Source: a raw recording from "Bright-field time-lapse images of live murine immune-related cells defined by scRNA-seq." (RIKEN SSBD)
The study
Single live mouse cells were filmed in bright field, then isolated by an automated cell picker and profiled by single-cell RNA sequencing, which gave each cell its type. One set covers three cell lines (T cell, leukemia, hematopoietic progenitor), apparently imaged as a mixture (inferred from the file name); the other covers primary blood CD4+ T, CD8+ T and B cells.

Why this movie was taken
It is one of many recordings in a collection pairing live-cell images with a sequencing-defined type; it was not chosen for any event. This cell was assigned to the T cell line. No treatment or control is recorded; medium, temperature and substrate are unknown. Greyscale transmitted light, Nikon Ti2-E, 20x objective, one focal plane, no reporter: brightness is optical contrast and depends on focus. 30 frames, 1 min apart, 0 to 29 min. The field is a 32 x 32 µm crop, enlarged 4x from 100 x 100 px (0.08 µm per pixel as shown), with fixed contrast and no averaging. The crop appears re-centred on the cell in each frame, so travel across the dish cannot be read.

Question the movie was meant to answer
What do the outline, size and internal bright-field texture of this cell look like over 29 min, and do they change?

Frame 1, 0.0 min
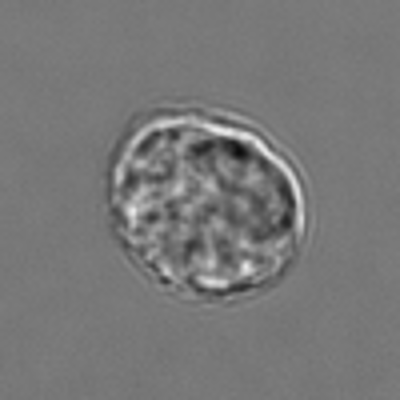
This is a single living cell of a mouse T cell line, later isolated and typed by its RNA. An actin cortex under the plasma membrane sets its outline, contracting through myosin II and tethered to the membrane by ERM proteins. Inside, a large nucleus leaves limited cytoplasm for mitochondria, vesicles and other organelles. Lymphocytes in general stay round when weakly attached, and polarise into a leading edge and uropod when chemokine or adhesion signals break cortical symmetry. With no recorded stimulus, the movie asks how much an unchallenged cell reshapes its surface and rearranges its contents over half an hour.

At the start the cell is rounded and unpolarised, about 14–15 µm across. Freshly isolated human T cells average only about 209 µm³, or 7.4 µm across, and nearly triple in volume on activation (PMC10225623), so this size fits a growing, proliferating line. The cell has a continuous border with no spread lamella, uropod or large bleb, suggesting an intact membrane under fairly even cortical tension; the edge is crisp beside a slight dip but dark and fainter opposite, probably because that side sits at another height. The dip shows that the cortex is not perfectly uniform. Coarse granularity, probably from organelles refracting light, fills much of the cell; a somewhat smoother region beneath the dip may be the nucleus, though without a DNA label and in one focal plane this is a guess. I see no condensed chromosomes or cleavage furrow, so division is not evident.

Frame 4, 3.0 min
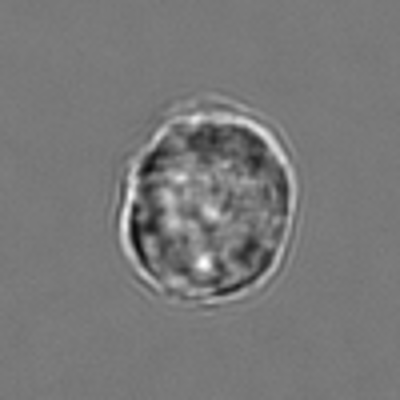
The cell is actively remodelling its cortex rather than resting as a passive sphere. The initial dip deepens at 1 min, setting off a broad shoulder beside it, then largely flattens by 2 min as a short bulge with a notch at its base appears on a different flank. By 3 min the bulge has gone, leaving a shallow indentation, and the cell is slightly oval, about 13–14 by 15 µm.

Local imbalance between actomyosin tension and internal pressure probably drives this. In other cells, blebs swell for 10–30 s where the membrane comes off the cortex, and retract over 1–2 min as a new cortex forms and contracts (PMC4632591); a brief actin-driven protrusion would also fit at this frame rate. No side stays dominant, so the cell has not stably polarised.

A bright granule, probably the same one throughout, first moves about 1.5 µm inward, then shifts about 3 µm along the inner periphery. Between 2 and 3 min some of the surrounding texture turns with it by roughly 12°, so a small turn of the whole cell probably contributes; the rest of the fine texture changes. The smoother region I suggested might be nucleus does not persist recognisably, weakening that guess.

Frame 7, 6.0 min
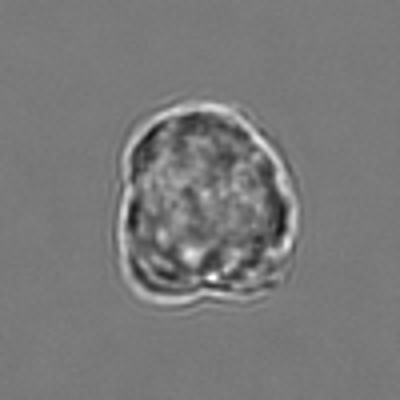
The cell is concentrating its surface remodelling at one pole, the first hint of a front–back axis. At 4 min it is nearly round, with bright granules clustered along one side. That side flattens at 5 min and a thin, faint margin extends from its corner. By 6 min it has become two broad lobes separated by a shallow cleft, with a bright granule just inside, and the cell is about 14 by 16 µm.

Local actin assembly may be pushing out ruffles, or pressure may be inflating neighbouring blebs between taut strips of cortex. The layered lines and faint edges in the lobes favour thin folds, but one focal plane cannot settle this. The cleft is confined to one pole, so it does not look like a division furrow.

The granules now lie mainly toward the lobed pole, while finer texture fills the opposite dome, where the nucleus might sit. The cell may instead have rolled, and three minutes is too short to call this stable polarity.

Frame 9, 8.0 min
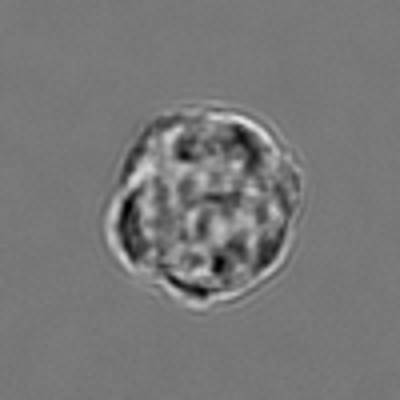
The cell gives up the one-sided pattern, so the front–back axis I suggested at 6 min was transient. By 7 min the cleft between the two lobes has nearly smoothed out. One small bulge remains at that pole, set off by a dark inner line, and a flank has drawn out into a blunt corner. By 8 min the cell is rounder, about 15–16 µm across, with shallow bulges on several sides separated by notches and a faint, thin margin on one flank.

The cortex is probably yielding and re-tightening at several sites, without one dominant front. The dark line could be cortex left beneath a bleb or the base of a fold; the faint margin fits a thin actin-driven ruffle or a bleb out of focus.

The bright granules sit near opposite flanks at 7 min, then cannot be followed into coarser texture at 8 min. Organelles may have been stirred as the cell deformed, but rolling or a focus shift could also explain this.

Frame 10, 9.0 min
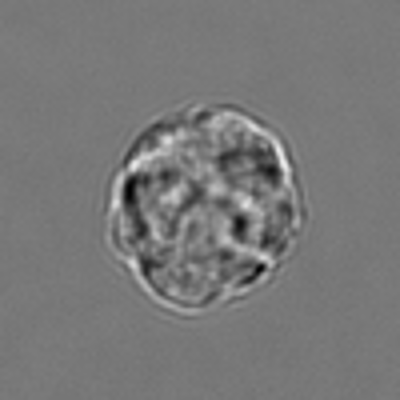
The cell keeps reshaping its cortex at several sites without growing noticeably or choosing a front, remaining about 15 by 16 µm. The small bulge underlined by a dark crescent at 8 min gives way to a broad, smooth dome. A shallow swelling with its own dark crescent now sits beside it, and a bright crease runs inward from the notch bounding that swelling. On the far side, a second bright line undercuts a smooth cap.

These lines are probably folds or taut cortical strips between yielding patches. The crease reaches only partway in, so I do not read it as a division furrow.

Several notches and the faint flank margin appear shifted the same way around the circumference. The cell may have turned slightly, or the weak cortical zones may have travelled, as in the circling blebs known from some other rounded cells; one interval cannot decide. The interior is rearranged too, with finer texture in the broad dome, but no organelle can be followed confidently enough to separate stirring from rotation.

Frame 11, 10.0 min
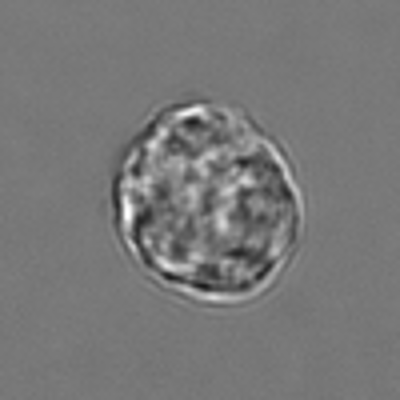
The cell pulls its surface back into a more even, rounded shape: the deep crease and its notch are gone by 10 min, as are the undercut cap opposite and the faint margin on the flank. The broad dome has flattened, and the outline is slightly more compact, about 14.5 by 15.5 µm. The crease's rapid loss supports a transient fold rather than a division furrow.

Actin and myosin have probably reassembled beneath the yielding patches, retracting them and evening out tension. Simple in-plane turning or circling blebs would have carried the notches around the edge, so neither explains their loss alone; the cell could still have rolled them out of the focal plane. Paired bright and dark lines follow much of the lower border, perhaps shallow folds left by retraction, although a focus shift could produce similar lines.

Finer granularity replaces the large dark patches inside. Some of those patches were therefore probably optical effects of surface folds, not organelles.

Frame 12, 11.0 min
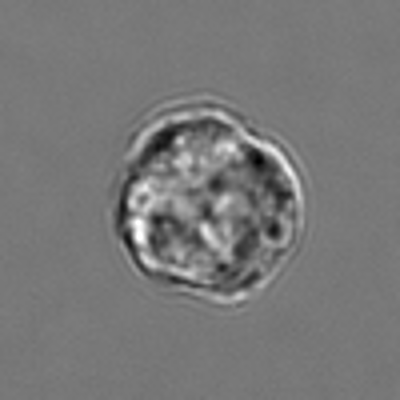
The cell's return to an even, rounded shape was only a pause: by 11 min it is yielding at several sites again, while its overall size stays near 14.5 by 15.5 µm. One side swells into a broad, smooth dome with a granule-poor dark band beneath its edge. A shallow notch separates it from a second bulge, and the opposite border sinks inward beside a rounded corner.

Cytoplasm has probably been pushed into patches where cortical tension fell, while neighbouring cortex held or contracted. The clear band would fit fluid entering a young bleb ahead of organelles, but the dome's edge also switches from dark to bright, so a change in its height relative to focus could contribute.

The paired lines along the sinking border persist, supporting a fold lasting at least a minute. The bright body at the nearby periphery probably persists too, arguing against a large roll. Two ring-like structures, about 1–2 µm across, become clear near opposite flanks; they may be vesicles or defocused granules.

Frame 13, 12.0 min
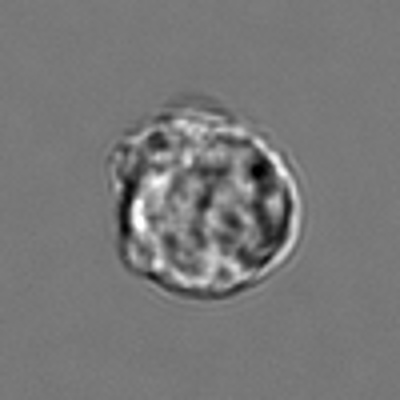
The cell draws in the broad dome and replaces it with a crumpled, ruffled surface, while the rest of its cortex rounds up. Along the former dome, the smooth edge gives way to irregular small folds, a flap about 1–2 µm wide at the flank and a thin, faint cap beyond the main border. Elsewhere the notch disappears and the sunken border becomes convex, leaving a main body about 14–15 µm across.

Retraction within one minute fits a bleb whose actin–myosin cortex has reassembled; in other cells, retracting bleb membrane often crumples this way. Actin-driven ruffles could also produce the flap, and the cap may be a new bleb or a fold outside the focal plane.

A bright body beside one flank and a dark spot opposite probably persist, each shifted only about 1 µm, so a large roll is unlikely. The two ring-like structures are no longer recognisable where they were, weakening the case for stable vesicles. Protrusion is now concentrated on one side again, but earlier reversals argue against calling this polarity.

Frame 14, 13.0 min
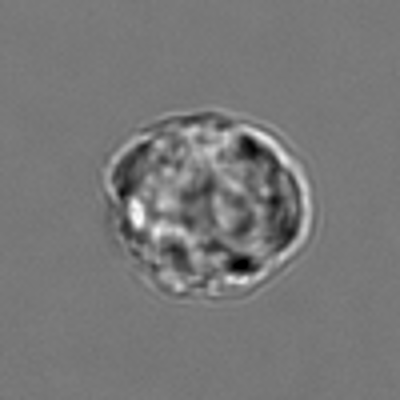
The cell smooths out its crumpled side and inflates a new shoulder there, so the yielding site has moved only slightly, not closed down. Where the small flap sat at the flank, a rounded, granule-poor bulge now has a continuous edge and ends in a notch. The faint cap beyond the border is no longer separate. The opposite flank also swells gently over a dark inner arc, so the cell is about 1 µm wider along that axis, roughly 15 by 16 µm.

Cytoplasmic fluid has probably pushed into cortex that had only just retracted, before organelles could follow. The smooth, clear bulge favours pressure-driven blebbing over actin ruffling, though a flap unfolding could look similar.

The bright body beside the notch barely moves, again arguing against a large roll. The lower border, sharply defined a minute ago, turns thin and uneven, with a dark patch just inside; small folds or a height change there could explain both. With bulging now on opposite flanks, the one-sided pattern has faded again.

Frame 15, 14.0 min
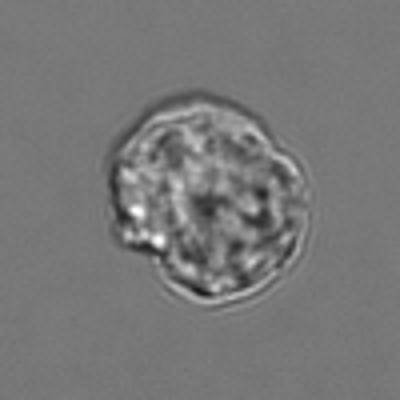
The cell draws in the clear shoulder of 13 min and buckles its cortex just beyond it, so the same flank goes from bulging to indented within a minute. The shoulder's granule-poor space now holds ordinary granular texture, while the thin, uneven border next to it has folded into a sharp notch about 1–2 µm deep. A smaller notch appears on the opposite flank, and the cell stays about 15.5–16 µm across.

Actomyosin has probably reassembled under the shoulder and pulled it in, letting organelles back beneath the membrane. The notch could be local contraction, or slack membrane folding beside swollen cortex. It reaches only partway in, so it does not suggest division.

The earlier bright body barely moves, but several bright spots now line the notch; they may be gathered granules or light refracted by the fold. A dark outer band along the upper border suggests that side has changed height, so a slight tilt may explain some of the changed interior texture.

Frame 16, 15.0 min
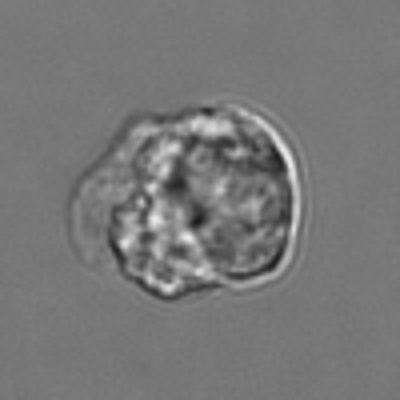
The cell pushes out its largest protrusion so far, a faint, granule-poor sheet or cap reaching about 3 µm beyond the granular body and stretching the cell to about 18 µm. It spans much of the flank that bulged and buckled over the last two minutes. The body itself stays about 15 µm across. The sharp notch has gone from that flank, but a shallow dip, under 1 µm deep, now sits about 6 µm further round, where coarse and fine halves meet; the notch may have relaxed, or turned with the cell.

The sheet's very low contrast suggests a thin layer, so branched actin may be driving a lamella-like ruffle. A broad bleb filled with clear fluid and partly out of focus would look similar, and the absence of granules fits either.

Coarse granules now crowd the protruding half, while finer texture fills a smooth dome opposite, perhaps over the nucleus. The same arrangement appeared at 6 min, so this may be a recurring front–back layout, though one frame does not establish polarity. The bright body that had marked orientation can no longer be identified, so the cell may have rolled as well as rearranged its organelles.

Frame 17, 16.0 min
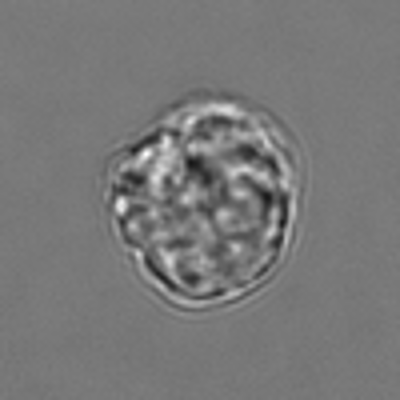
The cell withdraws its largest protrusion within a minute and rounds up again, so the layout at 15 min did not become a lasting front. The faint sheet or cap is gone, leaving only a thin rim and blunt shoulder on that flank, and the cell shortens from about 18 to 15 µm along that axis while measuring about 16.5 µm across it.

Actomyosin has probably pulled a bleb back in, or a ruffle has lost its actin support and folded onto the body; the speed fits both. The cortex stays uneven: a shallow notch bounds the shoulder, another lies further round the same flank, and the formerly smooth dome now has a faint, doubled border that may be a new low bulge or a fold.

Some bright granules remain near the withdrawn side, but coarse patches and a curved dark line now cross the dome's finer texture. That weakens its reading as nucleus, although rolling or a height change could hide one.

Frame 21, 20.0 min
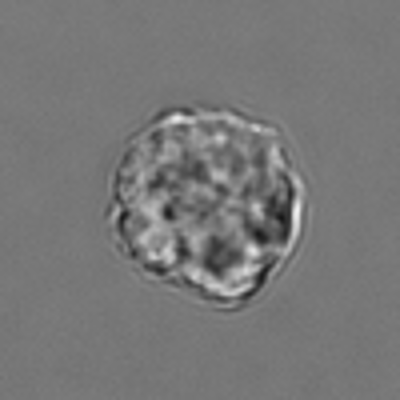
The cell keeps one flank uneven for several minutes instead of smoothing it, while its overall size stays near 15 by 16 µm. The blunt shoulder left at 16 min sharpens into a corner at 17 min, then becomes a small lobe about 2–3 µm wide, bounded by a clear notch, at 18 min. By 19 min the lobe is lower and broader, and by 20 min only a shallow bulge remains, while new dips and corners appear elsewhere on the border.

Cortical tension has probably stayed low or uneven here. Whether one bleb relaxed slowly or several followed one another cannot be told: in Arp3-depleted mouse T cells, blebs about 3 µm wide swell in roughly 19 s and retract in 32 s (PMC7028084), so a whole cycle could pass between frames. From 18 to 20 min the notch shifts about 5 µm around the edge, in the opposite sense to the shift at 8–9 min. From 19 to 20 min two corners move with it, which fits slight turning, though circling weak zones remain possible.

Granules inside the lobe suggest cytoplasm fills it, unlike the clear shoulder at 13 min. By 20 min coarse dark patches lie near the opposite flank and lower border, with finer texture elsewhere, but no organelle can be tracked to prove stirring.

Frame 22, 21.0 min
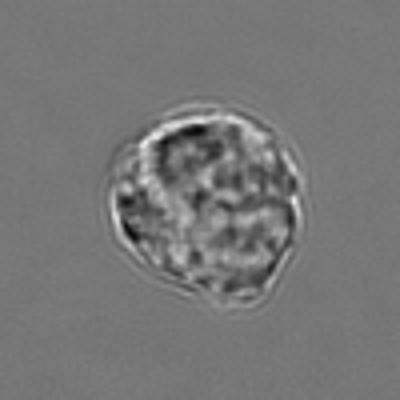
The cell tightens its lower flank and swells at the opposite upper side, so the yielding site has switched again without net growth (still about 15 by 16 µm). The upper border, scalloped a minute ago, becomes a smooth dome with a dark band beneath it. The notch and dips along the lower flank smooth out, leaving a small, low-contrast bulge about 2–3 µm wide at the lower end.

Recontracting cortex has probably displaced cytoplasm toward weaker cortex under the dome. A bright crease now runs about 5–6 µm inward from the dome's corner, with a faint margin outside it. This looks like a taut cortical fold between the dome and a lower lobe overlapping the flank; it stops partway, so it is not a convincing division furrow.

The coarse dark patches once near the opposite flank and lower border have faded, and new ones lie under the dome. Organelles may have moved, but the cell may equally have rolled or changed height, which could also account for part of the dome's sharper edge.

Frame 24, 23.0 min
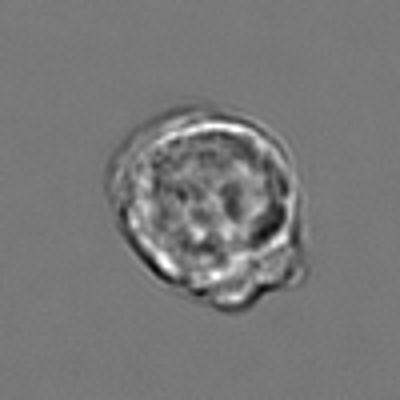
The cell yields on two opposite flanks while its granular body rounds up to about 12–13 µm, so the displaced material now sits in a fringe of lobes and folds. At 22 min the smooth upper dome gives way to small scalloped lobes on one flank, and the low bulge at the lower end becomes a blunt point. By 23 min the scalloped lobes have merged into a thin, faint cap, while the lower end has split into two lobes about 3 µm wide, with a tiny faint bleb at the outer tip.

A bright, curved line separates the lower lobes from the body. It may be contracted cortex left in place as membrane lifts outward, or the rim of the body under overlapping folds. The line also runs just inside the border of the neighbouring flank, where there is no lobe and the edge has turned from bright to dark; there it is probably only the fringe of an edge at a different height.

Fine texture inside the lower lobes suggests that some cytoplasm has entered them. The earlier crease and the dark patches under the dome have faded, but with that change in height, neither cortex left behind nor organelle movement is proven.

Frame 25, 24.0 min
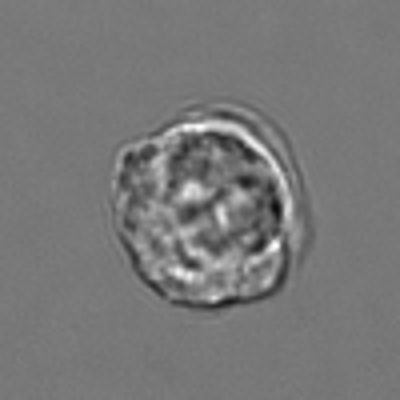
The cell's granular body expands into the fringe of lobes it had at 23 min, while a new clear cap lifts off the neighbouring upper flank. The two lower lobes merge into a broad, gently scalloped border, the tiny outer bleb disappears, and granular texture now reaches that edge. Most of the bright curved line that separated them is gone, leaving a stub beside one corner lobe. This fits old cortex under blebs being dismantled, letting cytoplasm and organelles through, although unfolding of overlapping membrane would look similar.

The earlier faint cap gives way to a low shoulder containing dark granules, probably another bleb filling. Further around, a thin margin widens to about 1.5–2 µm but stays granule-poor, as expected of a young bleb or thin ruffle.

The remaining stub and nearby dark patches barely shift, arguing against a large roll. The granular body is now about 14 by 15 µm, so its compact outline at 23 min was temporary.

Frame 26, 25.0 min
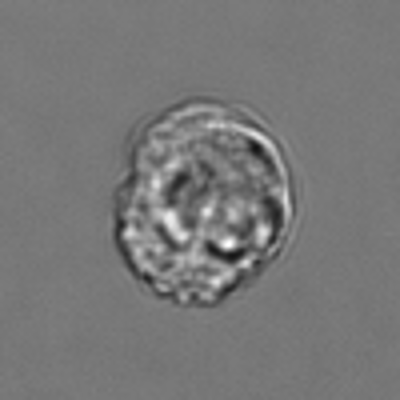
The cell draws in its lower bulges and fills the opposite end, lengthening to about 16–17 µm while staying about 14 µm wide. The lower corner lobe is gone, leaving a slanted flank with a faint trace outside it, and the neighbouring border has crumpled into folds about 1 µm wide. This fits blebs retracting as actomyosin reassembles and gathers slack membrane, with cytoplasm probably pushed toward softer cortex.

At the upper end, granular texture now reaches the outer edge and the bright inner line has faded there. Along the adjoining flank, that line persists and the clear margin has narrowed. One cap therefore seems to fill where old cortex is lost and withdraw where it remains, although the overlying fold may simply have moved. The low shoulder has given way to a notch and a small faint bulge.

New bright–dark arcs sit deep in the lower half. They could mark the nuclear edge, gathered organelles or overlying folds; a tilt or height change could also produce them.

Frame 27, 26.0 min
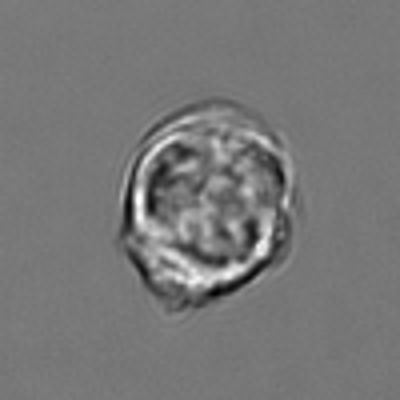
The cell gathers its granular contents into a round body about 12 µm across, leaving most of its surface as a fringe of caps and folds, much as at 23 min. The notched flank becomes smooth and the crumpled lower border evens out, except for a folded lobe about 3 µm wide at one lower corner and a small faint bleb on the opposite flank. Overall size barely changes, at about 14 by 17 µm, so the contents have been redistributed without obvious swelling.

A bright line now follows much of the body's edge, with a clear cap up to 2 µm thick above it. This could be contracted cortex beneath lifted membrane, or the outline of a large nucleus. Along the sides, however, the line runs just inside a dark border with little or no cap outside it, as an edge away from the focal plane would look; the cap above is the only place where two separate boundaries are clear. Granules reached the upper edge a minute ago, so the filling I described there was short-lived or only apparent. A dark arc low in the cell roughly matches one at 25 min, and may have been an early part of this inner boundary.

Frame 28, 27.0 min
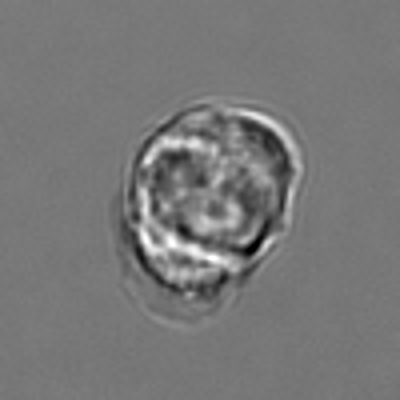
The cell fills the upper part of its fringe, or tilts it into focus, while pushing out a new clear cap beyond its lower lobe, so yielding moves outward in steps at that end. The folded lower corner has become a granular lobe about 8 µm across its base and 3 µm deep, bounded from the body by a bright line. A faint, granule-poor cap now extends nearly 3 µm past it, lengthening the cell to about 18 µm, close to its 15 min maximum. This fits a fresh bleb lifting from one that cytoplasm has already entered, though a thin actin-driven sheet would look similar.

Along one upper flank, the inner line is lost and granular texture reaches a smooth outer edge; beside it the line persists but is broken. Cortex dismantled beneath a bleb would disappear piecemeal like this. However, the border of that same flank also turns from dull to bright, so a change in its height may account for the loss, and a nuclear outline cannot be excluded. The small bleb opposite the lobe is gone, probably retracted. The dark arc low in the body persists, arguing against a large roll.

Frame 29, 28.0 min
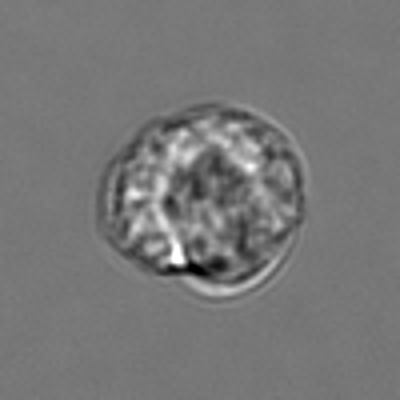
The cell collapses its outermost cap and rounds up, as it did after the 15 min protrusion, shortening from about 18 to 15.5–16 µm while widening to about 16.5 µm. The faint cap has shrunk to a thin margin about 1 µm wide, and granular texture now fills most of the cell. A bleb whose cortex has reassembled would retract this fast, but a thin actin sheet folding back would look similar.

The granular lobe, the bright line bounding it, the notch and the adjacent dark wedge appear to have shifted together, roughly 30–45° around the edge. That favours the whole cell turning, although a circling bleb could carry its crease along. The bright line reaches about 6 µm inward from the notch and fades, with no matching notch opposite, so it still reads as a fold rather than a division furrow.

The upper inner line has broken into scattered bright patches, consistent with old cortex being dismantled or with tilt. A smooth, bright-edged swelling beyond the notch may be the next yielding site.

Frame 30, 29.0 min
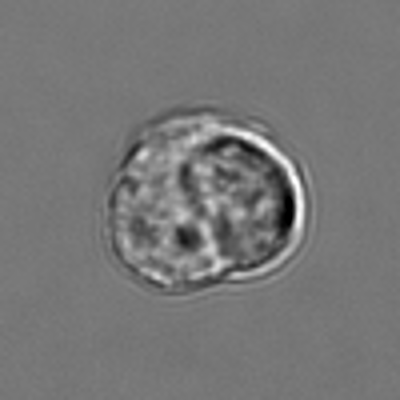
The cell swells beyond the notch into a broad, smooth dome, the site I suggested at 28 min might yield next. The dome now forms about half the outline, with granules set back behind a dark inner crescent. The notch has shallowed and moved back about 3–4 µm along the lower border, undoing most of its shift of the previous minute, so any turn was a rocking rather than a steady rotation. Its bright crease has faded, so contracted or folded cortex there has probably relaxed. A height change could also sharpen the dome's edge.

Fine granular texture fills the other half, where the thin flank margin is gone, as expected once a bleb has filled or withdrawn. A dark arc partly completes a round, 9–10 µm outline inside the dome; it may be nucleus, or the main body beneath an overlapping lobe. The cell is not pinched between its halves, so division still looks unlikely.

At about 15 by 16 µm, the cell ends near its starting size. Over 29 minutes its cortex reshaped repeatedly without clear growth, lasting polarity or visible division; one focal plane cannot separate organelle stirring from rolling.

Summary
This T-line cell behaves as a pressurised body inside a contractile actin–myosin cortex, and it reshaped that cortex almost continuously for 29 min. Where the cortex weakens or detaches, cytoplasm probably pushes the membrane out, and reassembled actomyosin then pulls it back; thin actin-driven ruffles may contribute. These mechanisms are inferred, since nothing is labelled. In Arp3-depleted mouse T cells a bleb swells and retracts in under a minute (PMC7028084), so whole cycles could pass between these frames.

The cell began rounded with one shallow dip (0 min), made two lobes at one pole (6 min), then yielded at several sites before evening out (10 min). A clear shoulder swelled at 13 min and filled or withdrew by 14 min. The largest cap or sheet, about 3 µm, appeared at 15 min and was gone at 16 min. One flank stayed uneven from 16 to 20 min. Fringes of caps and lobes surrounded a compact granular body at 23 and 26 min, partly filling, or changing height, at 24 and 27 min. A second long protrusion at 27 min collapsed by 28 min, and the cell ended as a broad dome beside a granular half (29 min).

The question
The movie answers this partly: clearly for outline, reasonably for size, weakly for internal texture. The outline is rounded but unstable, changing within single minutes between near-round (0, 10 min), capped (15, 24 min) and two-part (29 min). The granular cell stays roughly 14–16 µm across, reaching about 18 µm only with protrusions (15, 27 min); projected area varies by about 4% without a trend, so there is no sustained growth, though volume cannot be measured. The interior is coarsely granular. One bright body at the periphery probably lasted from 10 to 14 min, but most texture is barely recognisable a minute later even after allowing for turning in the plane, whereas a smooth, round cell of the same line keeps its texture from minute to minute. Stirring, rolling, tilt, focus and overlying folds could all contribute. Much of the border is dark rather than bright from 22 to 28 min, so height changes matter most there. No lasting polarity or division is evident. Of two other cells of this line, one remodels as fast (about 0.6 µm of edge movement per minute) and one becomes a nearly still sphere (about 0.1), so this activity is not universal.

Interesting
1. Caps start granule-poor, and granular texture later reaches the edge while an inner bright line breaks up (23–24, 26–28 min). This could be old cortex being dismantled beneath blebs. However, the line often lies just inside a dark, defocused border, and another cell of this line shows such a band without caps. Confidence is low to moderate for the sequence, low for the mechanism. Image membrane, F-actin and myosin together every 1–2 s at several heights, with and without myosin inhibition.

2. A finer-textured dome faces a coarsely granular half at 6 and 15 min, and a two-part layout returns at 29 min, although the dome then holds dark patches. The cell may have a hidden nucleus–organelle axis that outlasts its outline. Confidence is low, because tilt could mimic it. Track DNA, centrosome and mitochondria in 3D.

3. Notches shift around the edge in one sense at 8–9 and 27–28 min and in the other at 18–20 and 28–29 min. The cell may rock back and forth, or weak cortical zones may wander; neither a steady rotation nor a bleb circling one way fits. Confidence is moderate that features shift, low about which process. Track surface-bound beads alongside labelled cortex and nucleus; whole-cell turning should carry all of them together.

